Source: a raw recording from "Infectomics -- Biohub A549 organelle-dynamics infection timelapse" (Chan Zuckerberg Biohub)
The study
Live A549 human lung adenocarcinoma cells carrying fluorescent reporters are imaged in 3D over time on Mantis, a combined label-free and light-sheet microscope. With this marker there are three conditions, each 81 fields in one well: uninfected (B2), dengue virus MOI 5 (B3) and Zika virus MOI 5 (B4).

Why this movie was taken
It is one of many fields collected to record cells over time under infection; it was not chosen for what it shows. Left panel: fluorescence, green = CAAX-mScarlet (plasma membrane), magenta = H2B-IFP (nucleus). Right panel: label-free phase of the same field, one plane. No channel reports which cells are infected. 11 frames, 120 min apart, 5 h to 25 h after infection (taking the archive's 'hours post perturbation' as the first frame); 0.260 µm per pixel. Fluorescence is a projection that may not span the full cell depth, shown with gamma 0.7 and fixed contrast; the brightest parts can saturate. Bleaching, drift and focus are uncorrected. Fields of one well may overlap, so they are not independent replicates.

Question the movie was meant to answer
Do cell shape, plasma membrane, nuclei or cell number change between 5 h and 25 h after Zika virus addition, and if so how and when, compared with uninfected cells?

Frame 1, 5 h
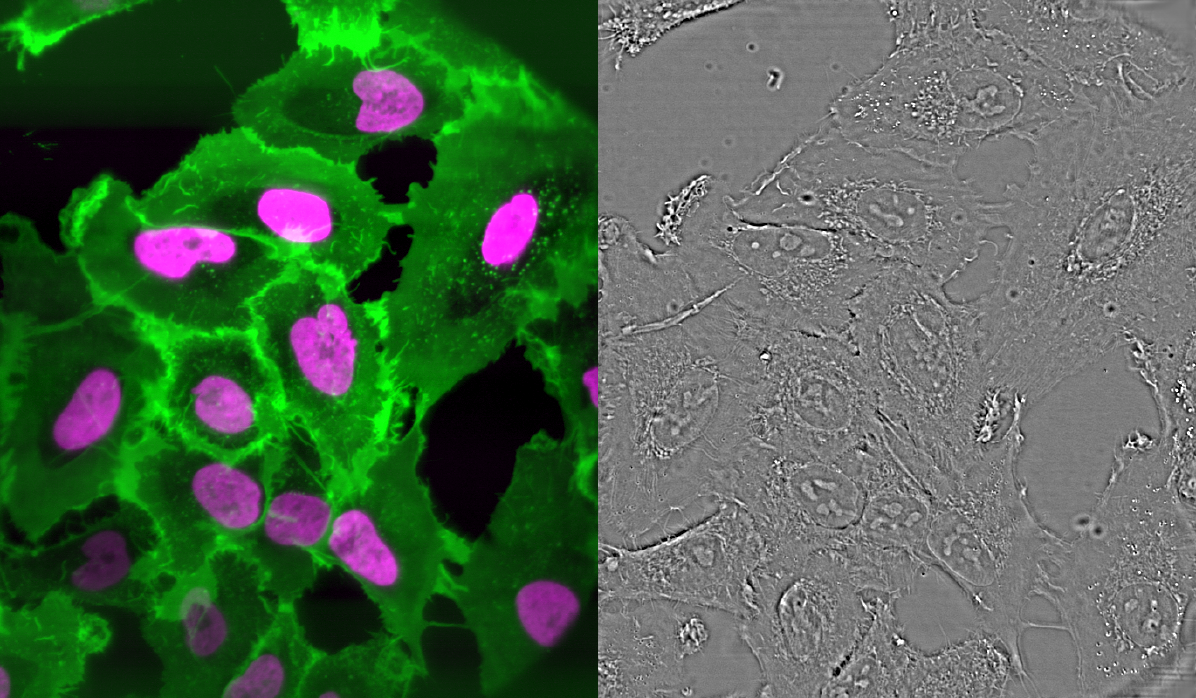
These A549 cells are lung epithelial carcinoma cells that spread flat, crawl, adhere to neighbours and divide. CAAX-mScarlet, held in the membrane by its lipid anchor, outlines the cell surface and some internal vesicles; H2B-IFP marks chromatin. In other work, Zika virus enters by endocytosis, remodels the ER into replication sites and releases progeny from roughly a day after infection, sometimes with large ER-derived vacuoles, rounding and death. The experiment asks whether such changes reach cell shape, membrane and nuclei by 25 h. Without an infection reporter, no single cell here can be called infected.

At 5 h the cells look healthy and adherent. They form a loose, subconfluent sheet of about fifteen cells, with CAAX concentrated where neighbours overlap or fold their membranes together, and open gaps at which free edges extend ruffles and thin protrusions. Small CAAX puncta near some nuclei are probably endosomes or other trafficking vesicles. All clearly visible nuclei are in interphase, with prominent nucleoli in phase; several are indented or lobed, which is common in this aneuploid line. H2B brightness differs between cells, probably reflecting uneven reporter expression. Phase shows perinuclear granules but no large vacuoles, so this is the early baseline.

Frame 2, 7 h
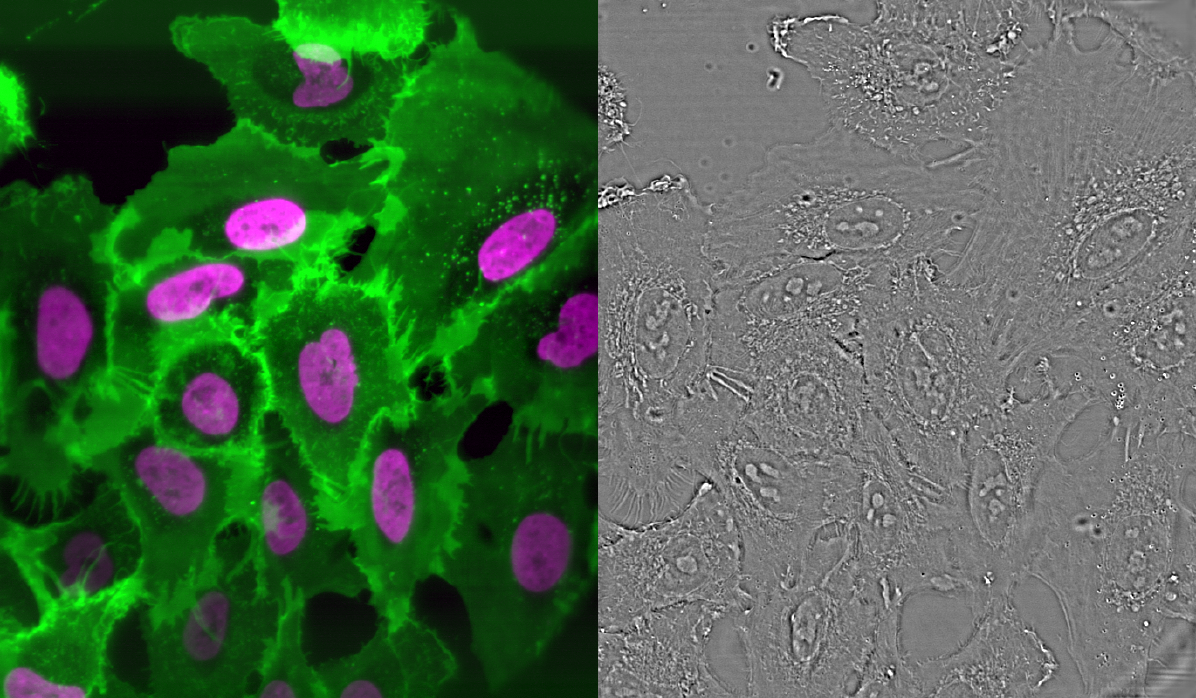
The sheet is closing its gaps by crawling and spreading, with no visible sign of injury. The large opening on the right has shrunk to small holes as a cell with an indented nucleus moves in from the edge and neighbouring lamellae advance. Fine CAAX-marked processes cross one of the remaining holes, so these cells are probably probing for contact before their margins meet. At the top, another cell extends a broad lamella into free space, its nucleus now partly overlapped by a neighbour's CAAX-rich membrane. Linear striations in phase within the flat cells are probably actin bundles under tension.

In the large cell at upper right, CAAX puncta look more distinct and gather beside the nucleus, where phase shows dense granules. This suggests endosomal or lysosomal traffic, though a focus change could contribute, and it is not specific to Zika. The central nucleus keeps its lobe, so that shape is stable. Clearly visible nuclei remain in interphase, without obvious rounding or large vacuoles.

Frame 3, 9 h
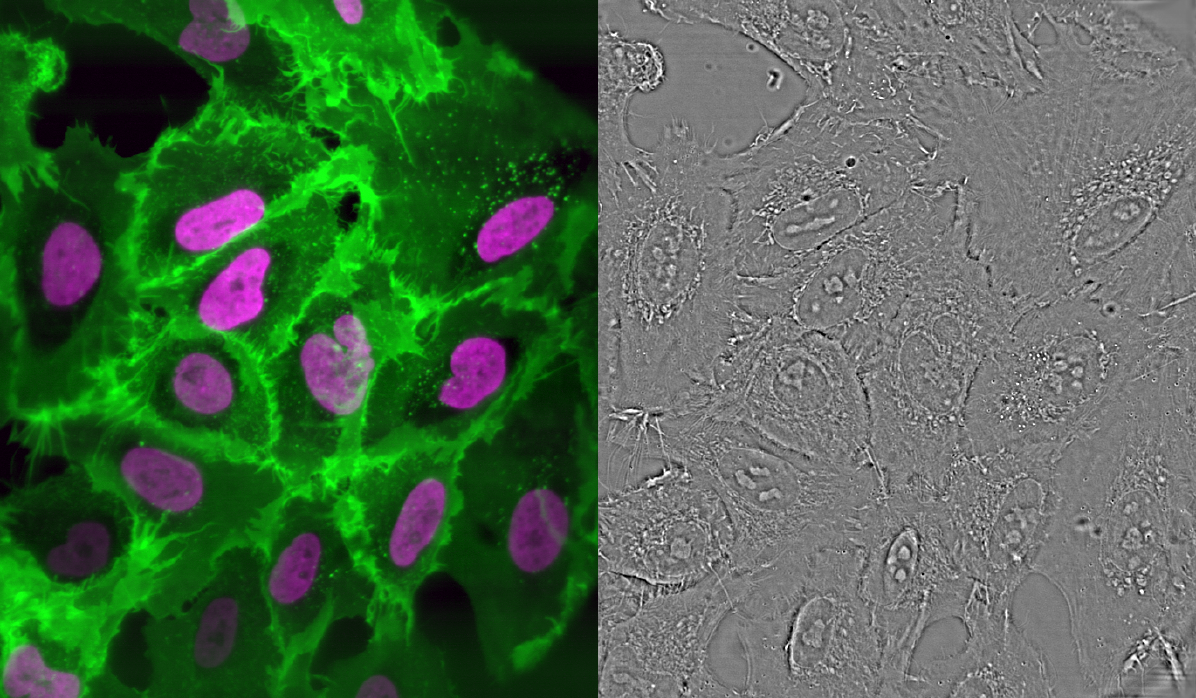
The sheet keeps closing, as the cells crawl past one another while staying in contact. The cell with the indented nucleus has moved about a nuclear length inward, and the small holes it was approaching at 7 h are now sealed. The top cell has crawled leftward along the upper gap, which has narrowed, but closure is uneven: the opening near the lower left, already visible in phase at 7 h, persists, crossed by fibres from the retreating cell above it.

The two cells with the brightest H2B have slid past each other and reoriented, and a CAAX-rich ridge now separates them, probably membrane overlapping or folded at their contact. The central nucleus, previously stable in shape, has a deeper cleft, with CAAX signal over its right side. Squeezing or overlap by the arriving neighbour could explain this, and so could nuclear rotation; it is not evidence of infection.

Perinuclear CAAX puncta persist in the upper-right cell, making a passing focus change less likely. Clearly visible nuclei remain in interphase, without large vacuoles or obvious death.

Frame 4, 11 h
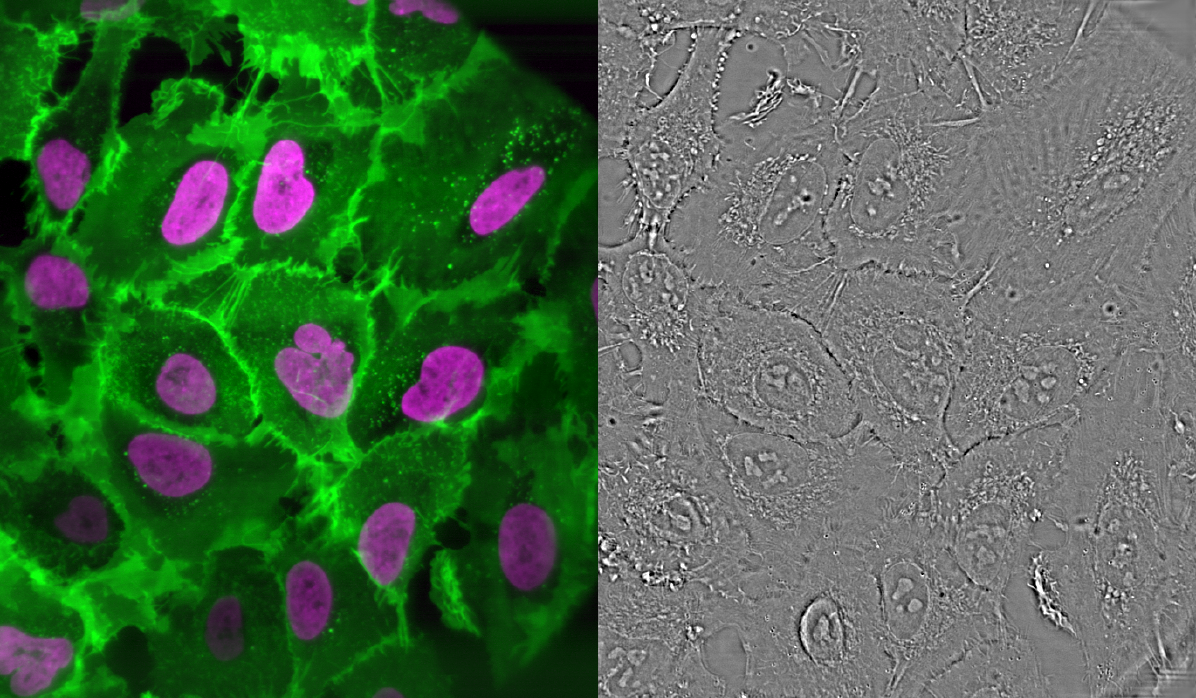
The cells are still mainly rearranging, and one has probably divided. Where a single interphase nucleus lay at the left edge at 9 h, two smaller nuclei of similar H2B brightness now sit in cells meeting at a narrow CAAX-rich contact. Two hours is enough for mitosis and early respreading, but no mitotic figure was captured, so a neighbour crawling in remains possible.

The two brightest-H2B cells have turned and now lie side by side. The lower one moved more than a nuclear length upward, and the two cells beneath have spread, meeting at a sharper junction; CAAX-marked strands there may be stretched adhesions or retraction fibres. Crumpled ruffles in the upper and lower-right gaps suggest edges still advancing and folding back.

The central nucleus now shows several distinct chromatin lobes despite less CAAX over its right side, so overlap alone cannot explain its shape. The upper-right cell's puncta persist. No large vacuoles or clear death appear.

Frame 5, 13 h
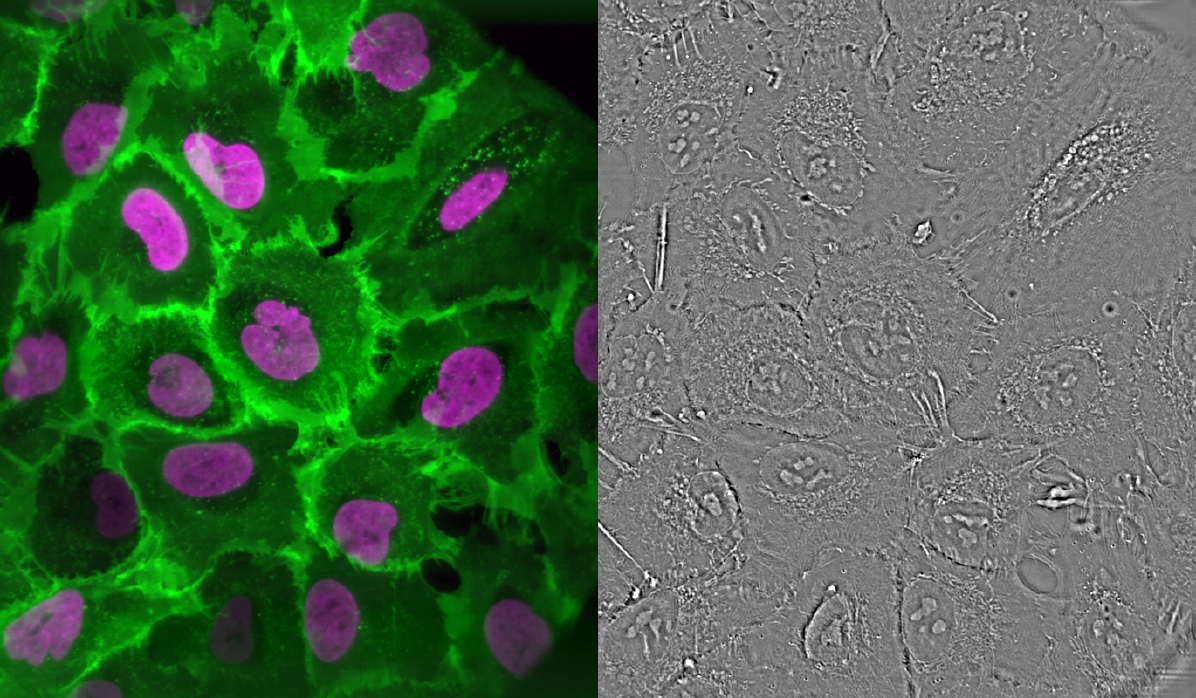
The cells keep crawling into free space and packing together, and the large upper opening is now nearly all covered. A cell has moved in from the top edge, and the two brightest-H2B cells have shifted left. The leading one has wedged between the probable daughters of 11 h, now about twice as far apart; this fits separation after division but does not prove it. Its nucleus has bent into a kidney shape, perhaps under squeezing, while CAAX-rich membrane from the contact overlaps its partner's nucleus. Closure remains uneven, with a small crescent-shaped gap opening above the central cell.

The central nucleus keeps its lobes although its cell has moved and spread, so this looks like a persistent nuclear shape.

The upper-right cell has changed most: its body looks narrower and spindle-shaped, with brighter CAAX puncta and dense phase granules packed around a slimmer nucleus. It may be contracting and thickening, from crowding, stress or infection; one cell cannot distinguish these. No mitotic figure, large vacuoles or clear death is visible.

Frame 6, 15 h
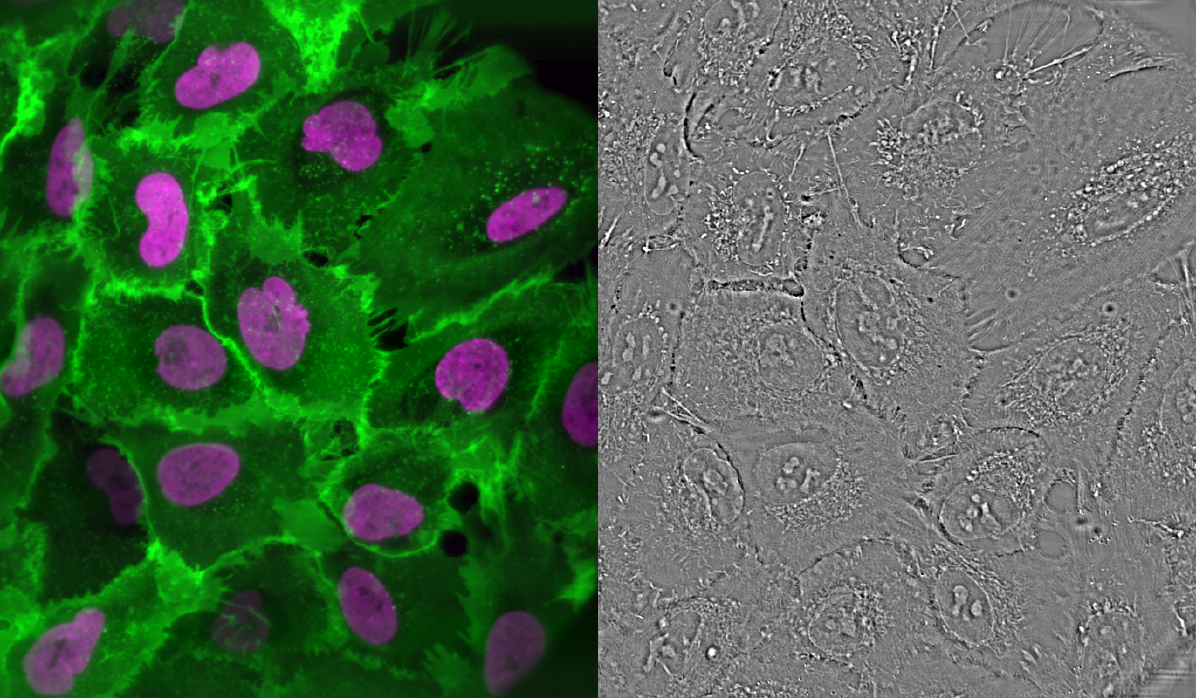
The cells are trading places, opening some space as they close other space. The two brightest-H2B cells, side by side at 13 h, have separated: the partner has apparently moved up about a nuclear length, while the lobed-nucleus cell at the top has come down into the vacated area. Fine CAAX strands and a small hole remain between the separated pair, probably retraction fibres from peeling membranes. The top cell's departure has similarly left fibres spanning a reopened upper gap, while the crescent above the central cell has shrunk to slits.

The kidney-shaped and central nuclei keep their shapes through these moves. The left-edge probable daughter's nucleus is now narrower beneath overlapping CAAX, suggesting squeezing by its neighbour.

The upper-right cell has respread, its granules and CAAX puncta less tightly packed though its nucleus stays elongated. Its 13 h narrowing was therefore at least partly reversible, which weakens the case for progressive injury. No mitotic figure, large vacuoles or clear death is visible.

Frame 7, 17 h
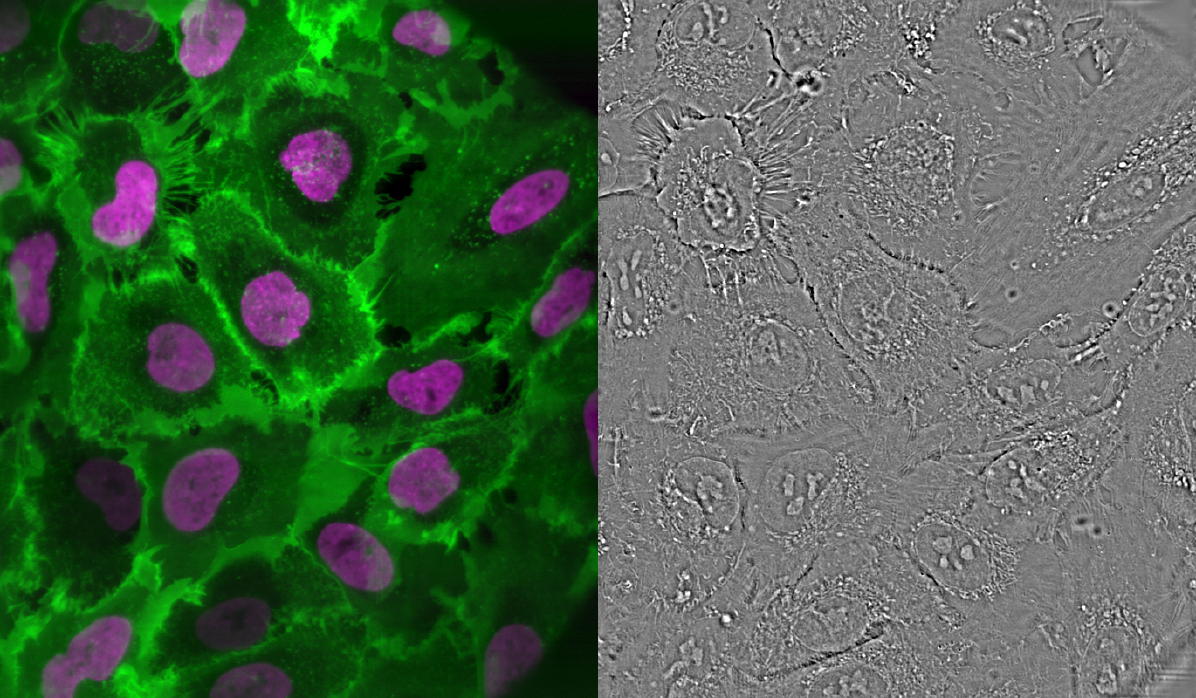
The kidney-nucleus cell, the leading one of the earlier pair, is pulling in its margins while staying tethered. At 15 h it met its neighbours along broad contacts; now CAAX-marked fibres, probably retraction fibres, fan out around much of its edge, and phase shows a sharply bounded, probably thicker body. Actomyosin contraction with adhesion loss could do this, before rounding for mitosis or under stress, but its nucleus remains bent and uncondensed.

The two lobed nuclei, in the top and central cells, now have rounder outlines, coarser H2B texture and less distinct nucleoli in phase. Early chromatin condensation is likely, because neighbouring nuclei keep sharp nucleoli and their earlier H2B texture, which argues against a general focal shift. The CAAX puncta over the top nucleus are probably overlying vesicles or membrane.

Elsewhere the sheet keeps rearranging: a cell has entered the upper-right gap, while a hole has opened beside the top lobed cell. The upper-right cell's CAAX puncta are sparser, so they are not accumulating steadily. No large vacuoles or clear death appear.

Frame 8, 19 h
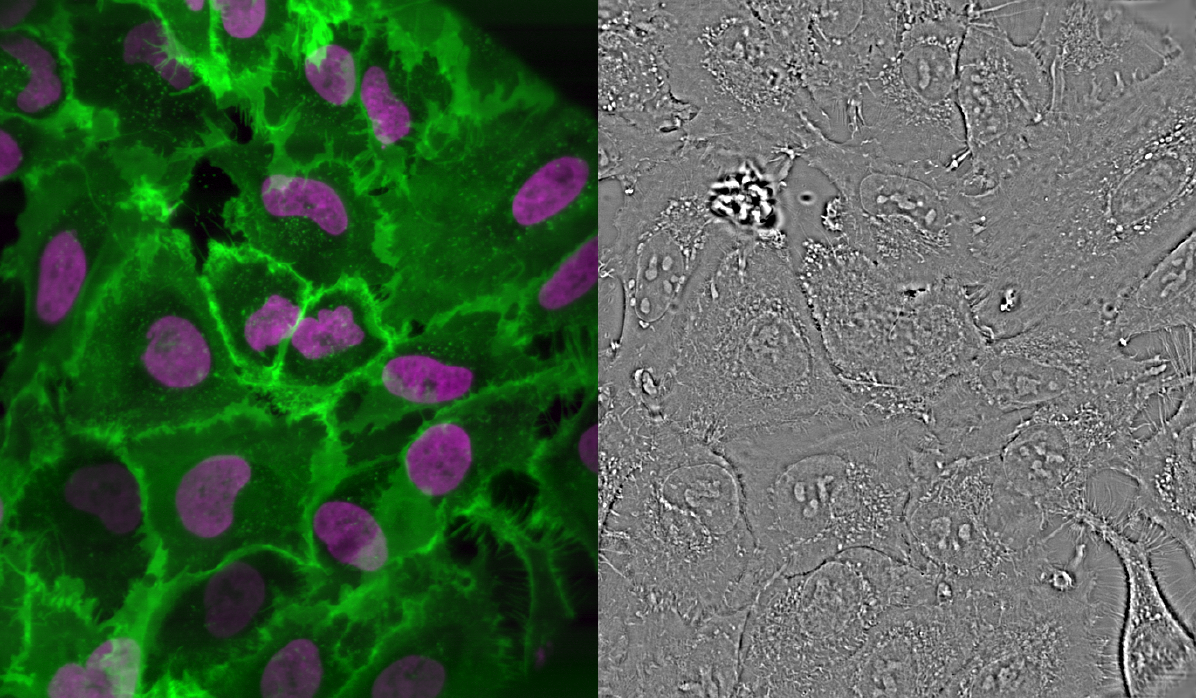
The central cell has divided, as its rounding nucleus at 17 h suggested. Two smaller, lobed nuclei (about 150 and 175 µm², from a parent of 270 µm²) now lie side by side within its former outline, split by a straight CAAX-rich boundary, and together carry about the parent's H2B signal. Chromatin has decondensed unevenly, as often happens soon after mitosis. The top lobed cell may also have divided: one small nucleus near its old position is irregular and carries about half its H2B, but three nuclei lie nearby and I cannot assign them all.

Where the kidney-nucleus cell contracted at 17 h, phase now shows a compact, strongly contrasting clump with crumpled CAAX membrane and no intact H2B nucleus. That cell has probably died. The bent nucleus farther right is unlikely to be its own, because it carries less than half of that cell's H2B signal while other non-dividing nuclei held theirs. A gap has opened beside the clump, the lower neighbour reaches toward it, and the left-edge nucleus has relaxed to an oval.

At lower right, another cell has retracted into a thick spindle trailing fibres; its H2B is barely visible, possibly because it rose beyond the projected depth. Neither retraction is specific to Zika, and no large vacuoles appear.

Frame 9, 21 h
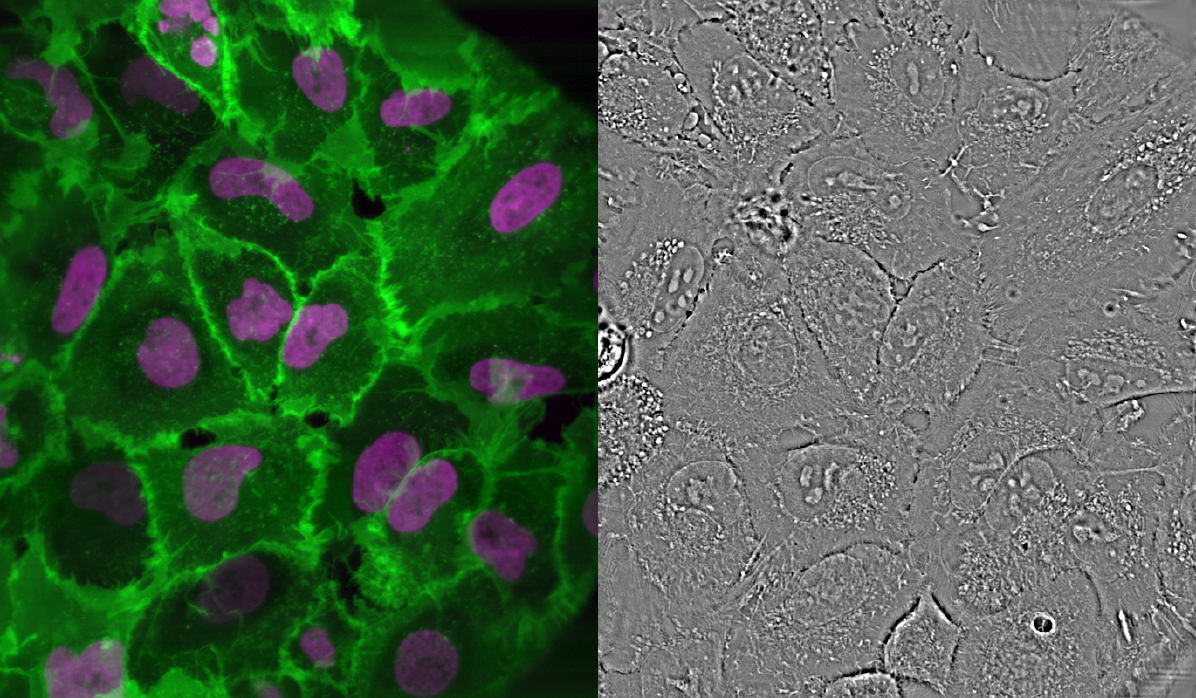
The sheet is repairing the gap beside the dying-cell site while cells keep dividing. The bent-nucleus cell has shifted and elongated toward the gap, which is now covered by CAAX-marked membrane. The phase clump is smaller and lower in contrast, with no nucleus of its own, favouring death and partial loss or clearance; engulfment is not visible.

The central daughters have spread behind a continuous CAAX-rich boundary. The right nucleus is smoother while the left stays lobed, so nuclear re-formation is uneven, perhaps inheriting the parent's irregular shape. At the lower edge, a small star-shaped cell with a sharp phase border lies beside a second rounded cell. Its compact nucleus holds about half the H2B of the nucleus there at 19 h, so these are probably newborn daughters that have not yet respread. A round nucleus nearby has coarser H2B and has lost distinct nucleoli, probably early prophase.

At the top, a narrow cell carries H2B in several rounded bodies. It is probably the dead kidney-nucleus cell's former partner; faulty mitosis or apoptosis could fragment the nucleus. A left-edge cell is now packed with round phase granules or small vacuoles, beside a refractile rounded body. Zika vacuolation is possible, but so are lipid droplets or stress. The lower-right spindle has probably respread or left.

